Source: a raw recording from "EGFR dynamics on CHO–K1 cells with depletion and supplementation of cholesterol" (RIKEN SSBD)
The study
Short single-molecule TIRF clips of living CHO-K1 (Chinese hamster ovary) cells were recorded to examine how membrane cholesterol affects the lateral diffusion and clustering of the EGF receptor. Control and cholesterol-depleted cells were filmed with and without EGF; cells given cholesterol back after depletion were filmed with EGF only. Each movie is a different field, so they are not before-and-after pairs.

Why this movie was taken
It is one of two listed recordings of depleted cells with EGF. Cells had 1 hour of methyl-beta-cyclodextrin (MbCD, dose unknown). EGF dose and timing are unknown; it was probably added before the clip. Single greyscale panel: GFP-tagged EGFR in the membrane facing the glass. A spot on a cell may be one receptor or several unresolved ones; spots outside cells may be background particles. The field is 55 µm across (0.072 µm per pixel); 100 frames at 30 per second, about 3.3 s, as listed by the archive. Each frame is lightly smoothed in space, with no time averaging or photobleaching correction. Contrast is fixed within this movie, so brightness cannot be compared between movies. Fine grain and faint lines are probably camera noise.

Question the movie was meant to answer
How do EGFR spots move and group on the basal membrane of cholesterol-depleted cells given EGF?

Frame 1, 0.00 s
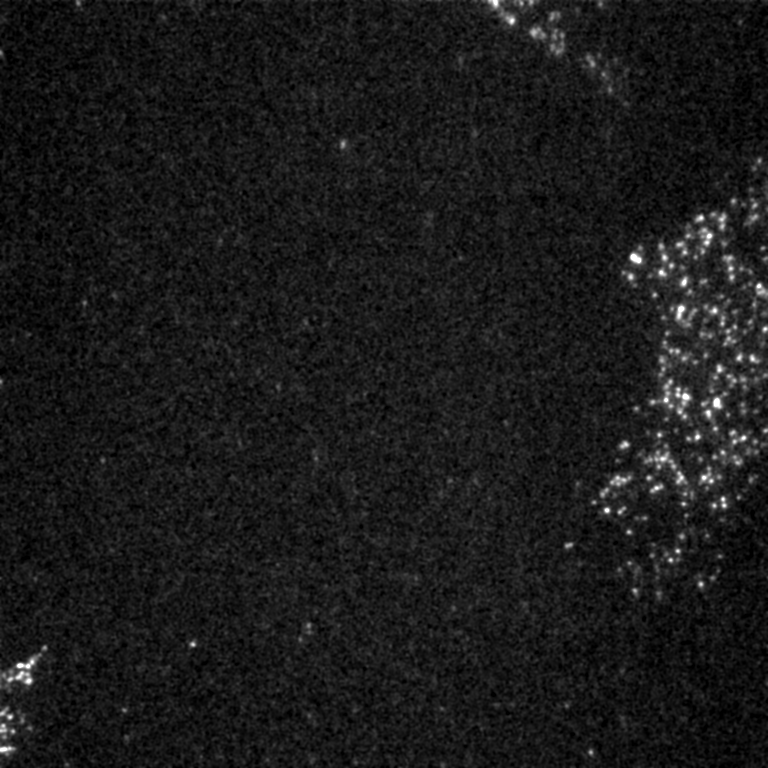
EGFR is a single-pass receptor of the plasma membrane. When EGF binds, receptors dimerise, phosphorylate one another's tails and recruit adaptor proteins, and in CHO-K1 cells they then slow down and form larger groups within minutes (PMC6076334); in other studies they also enter clathrin-coated pits. Cholesterol orders the lipids around them, and MbCD extracts it, so the clip asks how ligand-exposed receptors diffuse and cluster in a membrane altered in this way. Depletion might free receptors from ordered nanodomains, but reports from other cells also describe slower diffusion and blocked coated-pit budding, so either outcome is plausible.

At the start, the EGFR-GFP in the largest visible cell is already divided into about 200 separate spots across the membrane attached to the glass. Their brightness varies continuously over about threefold, without a distinct bright class, so single receptors and small groups cannot be told apart by eye; the brightest spots saturate the display. Among these is a close pair at a corner of the cell edge, two emitters or assemblies a few tenths of a micrometre apart. Toward its lower end the cell's spots thin out and fall into short rows, perhaps along narrow protrusions or where the membrane adheres only in patches. Two other cells show only their margins; the softer spots of the upper one suggest membrane slightly farther from the glass. A single frame cannot show mobility, or whether EGF caused this grouping.

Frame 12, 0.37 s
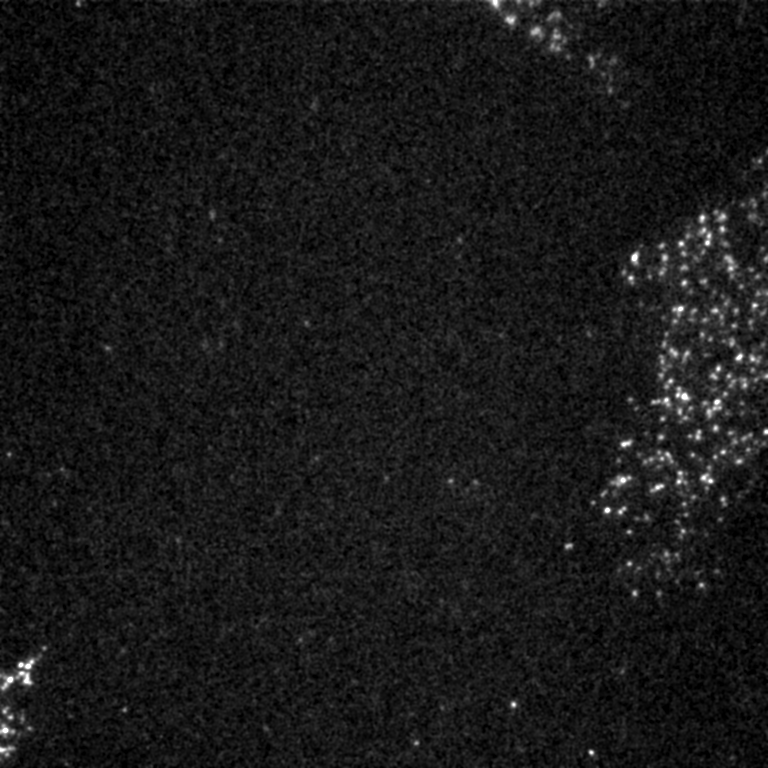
Over about a third of a second, most EGFR assemblies stay where they are. Some 60% of the spots seen at 0.00 s still have a spot within 0.14 µm at 0.37 s, against about 4% expected by chance; the rest have dimmed, moved or gone dark. Receptors of CHO-K1 cells diffuse at about 0.16 µm²/s before EGF and 0.065 µm²/s at 60 nM EGF (PMC6076334), and would spread about 0.3 to 0.5 µm in this time, so the persistent spots are slow or confined, perhaps in larger assemblies, coated pits or cytoskeletal corrals.

Change comes mainly as signal lost or regained at these sites. A curved row in the lower part loses some of its fainter linking members, while the spots at its crest and at its lower end keep their places. The corner pair loses one partner's share of the signal and becomes a more upright, compact shape without leaving, as expected if a few emitters inside it bleach or blink. The cell outline is stable, so cell movement does not explain these changes, and no sustained clustering is evident.

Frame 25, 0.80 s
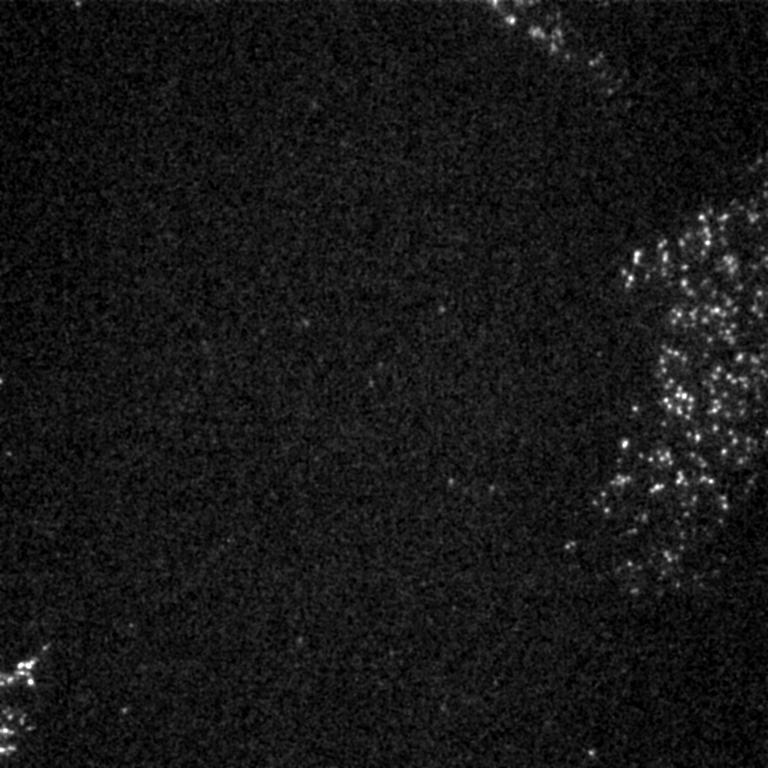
Some EGFR assemblies stay anchored while their fluorescence changes in sudden steps, and this interval shows flicker and loss of signal more clearly than clustering. In the largest cell, a bright spot near the lower free edge has held its place since the start, then loses about half its signal in a single frame at 0.80 s. At the sparse lower tip another steady spot drops almost to background in the same single-frame way. GFP bleaching or blinking in spots holding only one or a few receptors is the likeliest cause. Endocytosis normally takes tens of seconds, and a diffusing receptor should have left a track.

The group along the mid-edge persists as a tight set of separate spots, suggesting local confinement without fusion into one assembly. Just inside it, a few spots brighten together near 0.70 s and then dim, more like flicker of fixed sites than stable clustering. The corner assembly stretches into two lobes, perhaps two unresolved receptors or assemblies shifting slightly apart or taking turns to emit. Whether cholesterol loss or EGF causes this confinement remains open.

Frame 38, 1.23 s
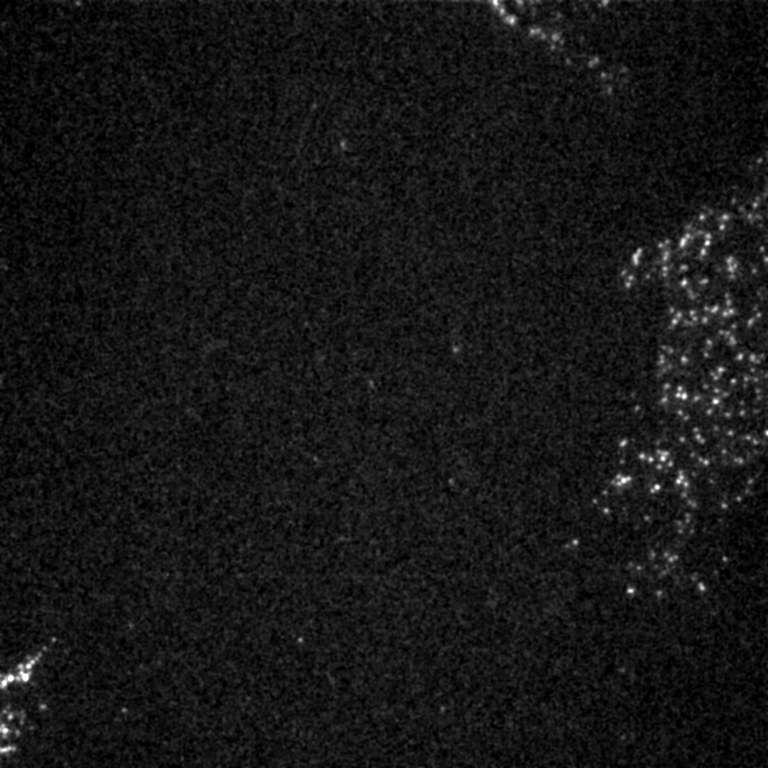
EGFR assemblies are both losing and regaining signal while staying in place, so most of this membrane looks like anchored sites with changing fluorescence, not a freely mixing sheet. The free-edge spot that dropped at 0.80 s is bright again by 0.83 s, and the one at the sparse lower tip, dark for only about 0.1 s, is back at its earlier level by 0.90 s at the same place. Full return at one position fits GFP blinking and rules out bleaching or uptake for these two drops. A second spot on the lower free edge holds its position until about 1.00 s, falls to about half by 1.10 s and stays dim; a nearby group that brightens around 1.00 s only returns to the level it had before.

One gain looks more substantial. Inside the upper half of the cell, a site that was faint rises several-fold by about 1.13 s and stays bright, as a receptor joining or being trapped would do, although recovery from a long dark state would look similar. The mid-edge group thins as members fade in place. The corner assembly remains fixed and elongated.

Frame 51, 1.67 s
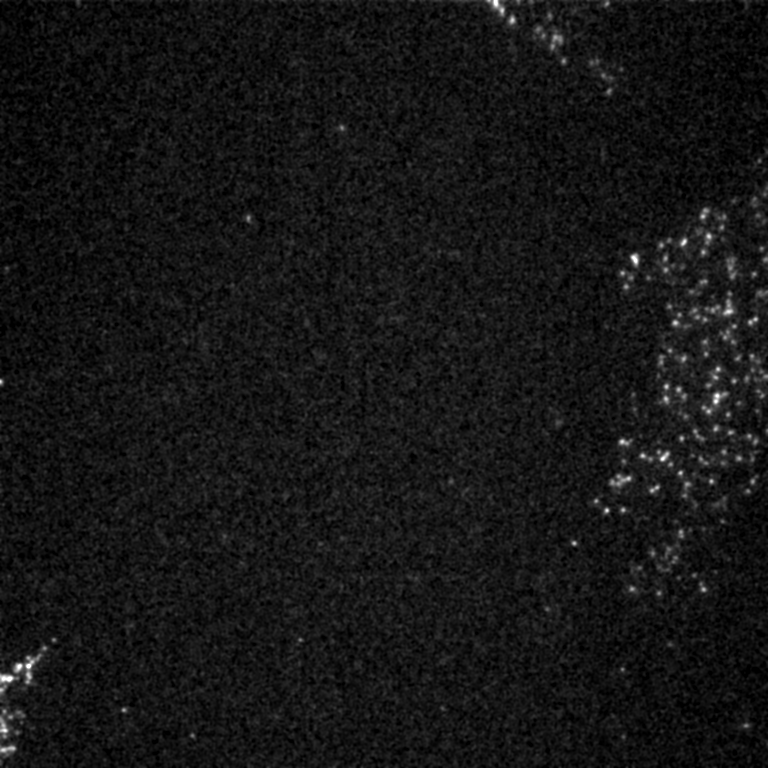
Receptor assemblies keep gaining and losing fluorescence at fixed sites, with single lasting gains set against a wider loss, so there is still no clear net build-up of EGFR clusters. On the lower free edge of the largest cell, the spot that blinked at 0.80 s dims again and brightens once more by 1.27 s, then weakens after 1.63 s, all at one place. Such reversals argue against simple bleaching; GFP blinking, or receptors briefly entering and leaving a confined area, fits better. A compact group just inside it drops by roughly 40% around 1.50 s and does not recover by 1.67 s, as bleaching of some members would produce.

The clearest gain is deeper in the cell, where a site next to a bright assembly rises from near background to full brightness between about 1.2 and 1.6 s, so that the two now stand as a pair about half a micrometre apart. A receptor captured beside an existing assembly would look like this, but so would a GFP leaving its dark state. Interior sites otherwise hold their positions as well as those near the edge, and there is no sign that the cell's centre is freer.

The corner assembly alternates between a stretched and a compact, brighter form, as expected if a few unresolved receptors or assemblies shift or blink within a small zone.

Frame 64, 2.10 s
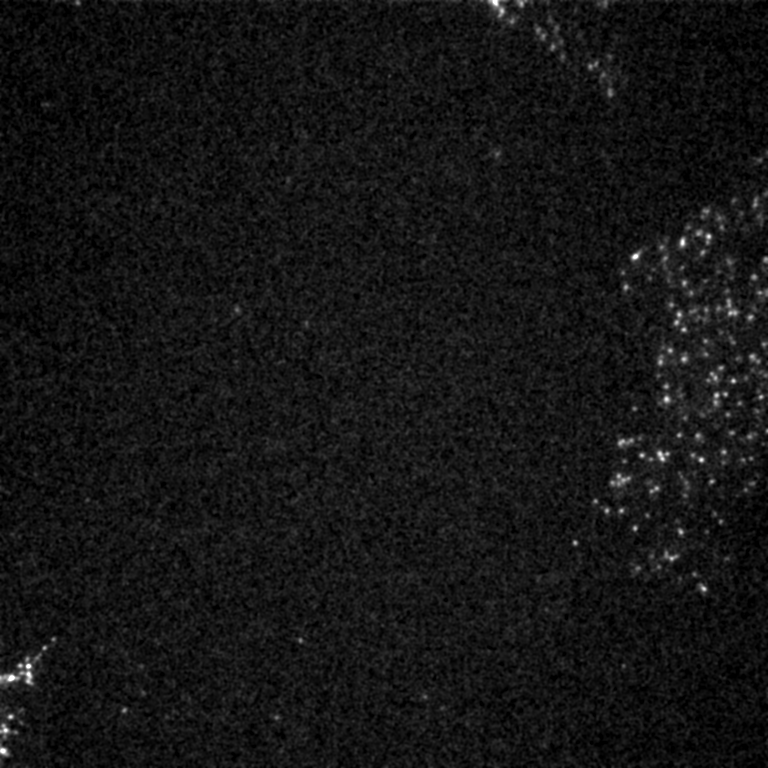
EGFR signal in the largest cell now thins mostly by assemblies fading where they sit. Just inside the middle of the free edge, the brightest member of the local group stays in place and strong until about 1.93 s, weakens, then loses most of what remains in one frame at 2.10 s, while two neighbours nearer the edge stay lit. Bleaching of one GFP after another, a reversible dark state or receptors leaving a shared confinement zone would all look like this so far. The blinking spot on the lower free edge halves at 1.93 s in a single frame, a stepwise loss expected from an assembly of only a few GFPs.

At the sparse lower end, two spots go dark between 1.70 and 1.87 s while another at the tip persists unchanged, so these sites change independently and the whole tip has probably not lifted from the glass. The interior pair stays bright and still through most of the interval.

The corner assembly stays anchored but goes from stretched to compact and then stretched along a different direction, which supports a few unresolved emitters shifting or blinking within a small zone. No general merger offsets the fading, so loss of signal increasingly limits any reading of cluster size.

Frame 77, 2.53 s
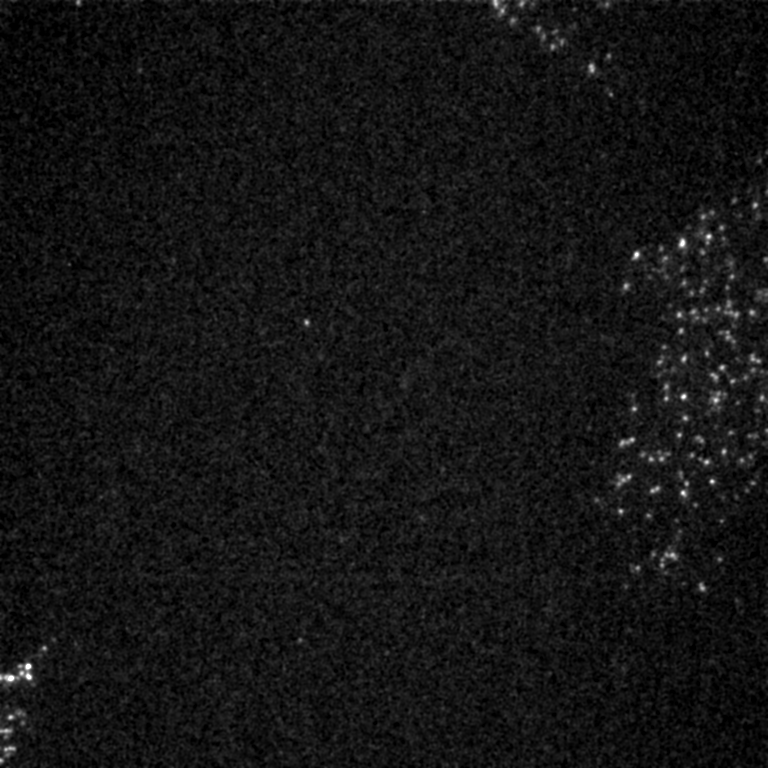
EGFR stays arranged in fixed places while its fluorescence keeps changing, and in the largest cell the net change is again thinning. The mid-edge assembly that went nearly dark at 2.10 s is bright again from about 2.23 s at the same site, so that loss was reversible and not bleaching. The neighbouring interior pair, present since before this interval, peaks at 2.17 s and again near 2.27 s before its lower member fades by 2.33 s; it is a lasting pair of sites and not a brief encounter. The blinking spot on the lower free edge, reduced stepwise since the start, disappears in one frame at 2.43 s, as the last GFP of a small assembly would. A group just inside that edge dims modestly to a short row of spots by 2.53 s.

The clearest gain is in the upper cell, where a site near its outer margin rises about threefold between 2.10 and 2.40 s and stays bright, possibly receptors gathering. A straight row of spots across the upper half of the largest cell keeps its place throughout; cytoskeletal or adhesion structure might hold those receptors, but chance alignment of fixed sites is possible.

The corner assembly dims, recovers and dims again without leaving. A stationary spot on bare glass brightens late in the interval, so flicker alone cannot be read as receptors joining or leaving.

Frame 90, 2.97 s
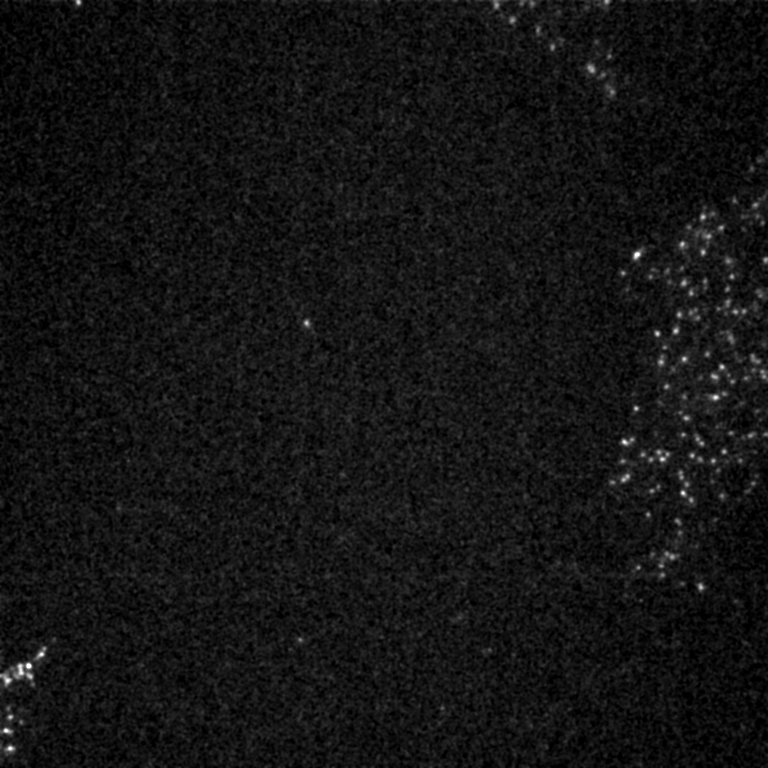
EGFR in the depleted cell still sits mostly in local sites whose occupancy or brightness keeps changing. The straight row across the upper half loses several of its middle members from about 2.67 s, at least one of them within a single frame, while its end members stay put. The row is therefore fading member by member in place, as GFP bleaching would do, and not dispersing by diffusion; whether a fixed structure holds these receptors remains open.

Some other losses are abrupt. A spot on the lower free edge holds its place through 2.83 s and is gone by 2.90 s, and the bright mid-edge assembly stays put until 2.93 s, then drops by more than half by 2.97 s. Bleaching or blinking of a few GFPs fits better than endocytosis. A group beside that assembly becomes brighter and more compact around 2.83 s, perhaps a brief approach of receptors.

Gains continue at single sites. The spot on the lower free edge that fell at 1.10 s has climbed back toward its starting brightness by 2.87 s, which could be receptors gathering there or GFPs leaving a dark state. The outer site of the upper cell that brightened earlier keeps its raised signal. The corner assembly remains anchored, and there is still no general cluster growth.

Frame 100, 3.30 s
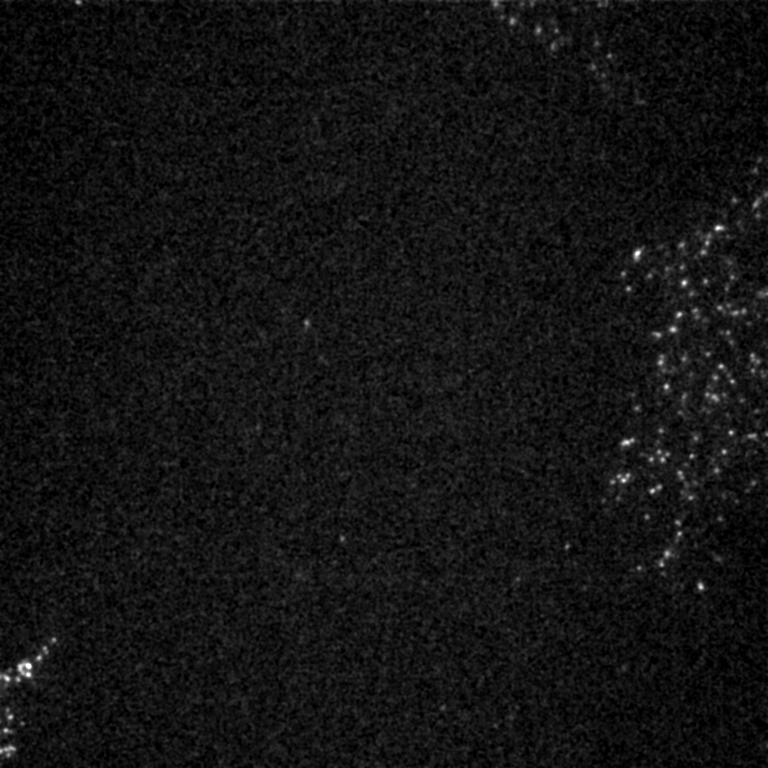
EGFR ends the clip as it has behaved throughout, held at fixed sites whose fluorescence flickers and falls. The corner assembly, a close pair and a small group at the lower free edge, the spot at the sparse tip and many interior spots keep the positions they had at the start, so confinement outlasts the flicker and is not limited to the cell's margin. Just inside the mid-edge, the assembly that fell at 2.97 s flares again at 3.13 s and is weak by 3.20 s; the same site switching on and off points to blinking, not to new clustering.

The upper cell's outer spots, raised for about a second, dim together between about 3.20 and 3.30 s, while its inner margin stays level. Loss shared by neighbours within 0.1 s might mean that this strip of membrane lifted slightly from the glass, though chance blinking is possible. In the lower cell, a bright marginal group sits at sites occupied since 0.00 s, and this cell has lost only about a third of its signal, against about 70% in the largest cell, so fading is not uniform across the field.

EGFR is therefore mostly confined here, with no clear net cluster growth over 3.3 s. This movie alone cannot assign that to cholesterol loss or EGF.

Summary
EGFR is a mobile membrane receptor that pairs when it binds EGF and, in other studies, then slows, groups and enters coated pits. Cholesterol depletion changes the lipids around it and can disturb each step. In this depleted, EGF-exposed cell, receptors were already in about 200 separate spots at 0.00 s, and most of those spots did not travel. About 60% were still within 0.14 µm of their place a third of a second later and nearly half after 1 s, against 3 to 4% expected by chance, in the interior as much as at the margin. Change came mainly as fluorescence switching at fixed sites. Drops at 0.80, 2.10 and 2.97 s reversed within about 0.15 s, as GFP blinking would. Others, such as the loss of a free-edge spot in steps ending at 2.43 s, look like bleaching of a few GFPs. Two rows of spots faded member by member in place, so they did not break up by diffusion, but they may still be chance alignments. The large cell lost about 70% of its signal and about 30% of its spots by 3.30 s. Bleaching probably explains most of this, although receptors leaving the membrane near the glass cannot be excluded.

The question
The movie answers this partly. On motion, the visible population is mostly confined: spots that could be followed for at least a third of a second moved with an apparent diffusion of only about 0.01 µm²/s, a value biased low because fast receptors are hard to follow. In other CHO-K1 cells the mean falls from 0.16 to 0.065 µm²/s with 60 nM EGF (PMC6076334). On grouping, brighter spots exist from the start. Single sites gained signal for about half a second to more than a second, from about 1.13 and 1.6 s inside the large cell and 2.4 s in the upper cell, but total signal fell and no net cluster growth appears. Across the study's other clips, the share of spots still in place after about 1 s was 35% in the second depleted cell field with EGF and 40% in the control with EGF, but 26% in depleted and 19% in control cells without EGF. This fits EGF holding receptors in place and shows no separate effect of depletion, but with only one or two fields per condition it is a hint, not a test.

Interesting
1. Interior sites last as long as those at the margin, and many keep their positions for the full 3.3 s. Coated pits, cortical actin corrals or adhesions spread across the basal membrane might hold the receptors. Confidence in the confinement is high, but low in its cause. Imaging clathrin, actin and paxillin markers together with EGFR would test this.

2. A site at the sparse lower tip has nearly constant brightness for 3.3 s except for about 0.1 s near 0.80 s, when it goes almost dark and returns at the same place. One GFP blinking explains this better than a trap that receptors leave and re-enter. Confidence is moderate. Photostable dyes, or a fixed-cell control, would separate these.

3. The lower cell keeps about two thirds of its signal, including spots along its pointed projection, while the large cell keeps under a third. Uneven illumination, display saturation, or resupply of receptors could explain this. The projection may be a retraction fibre or filopodium that restricts diffusion. Confidence in the difference is moderate to high, but low in its cause. Mapping the illumination and tracking along the projection with a membrane dye would show whether receptors are retained there.

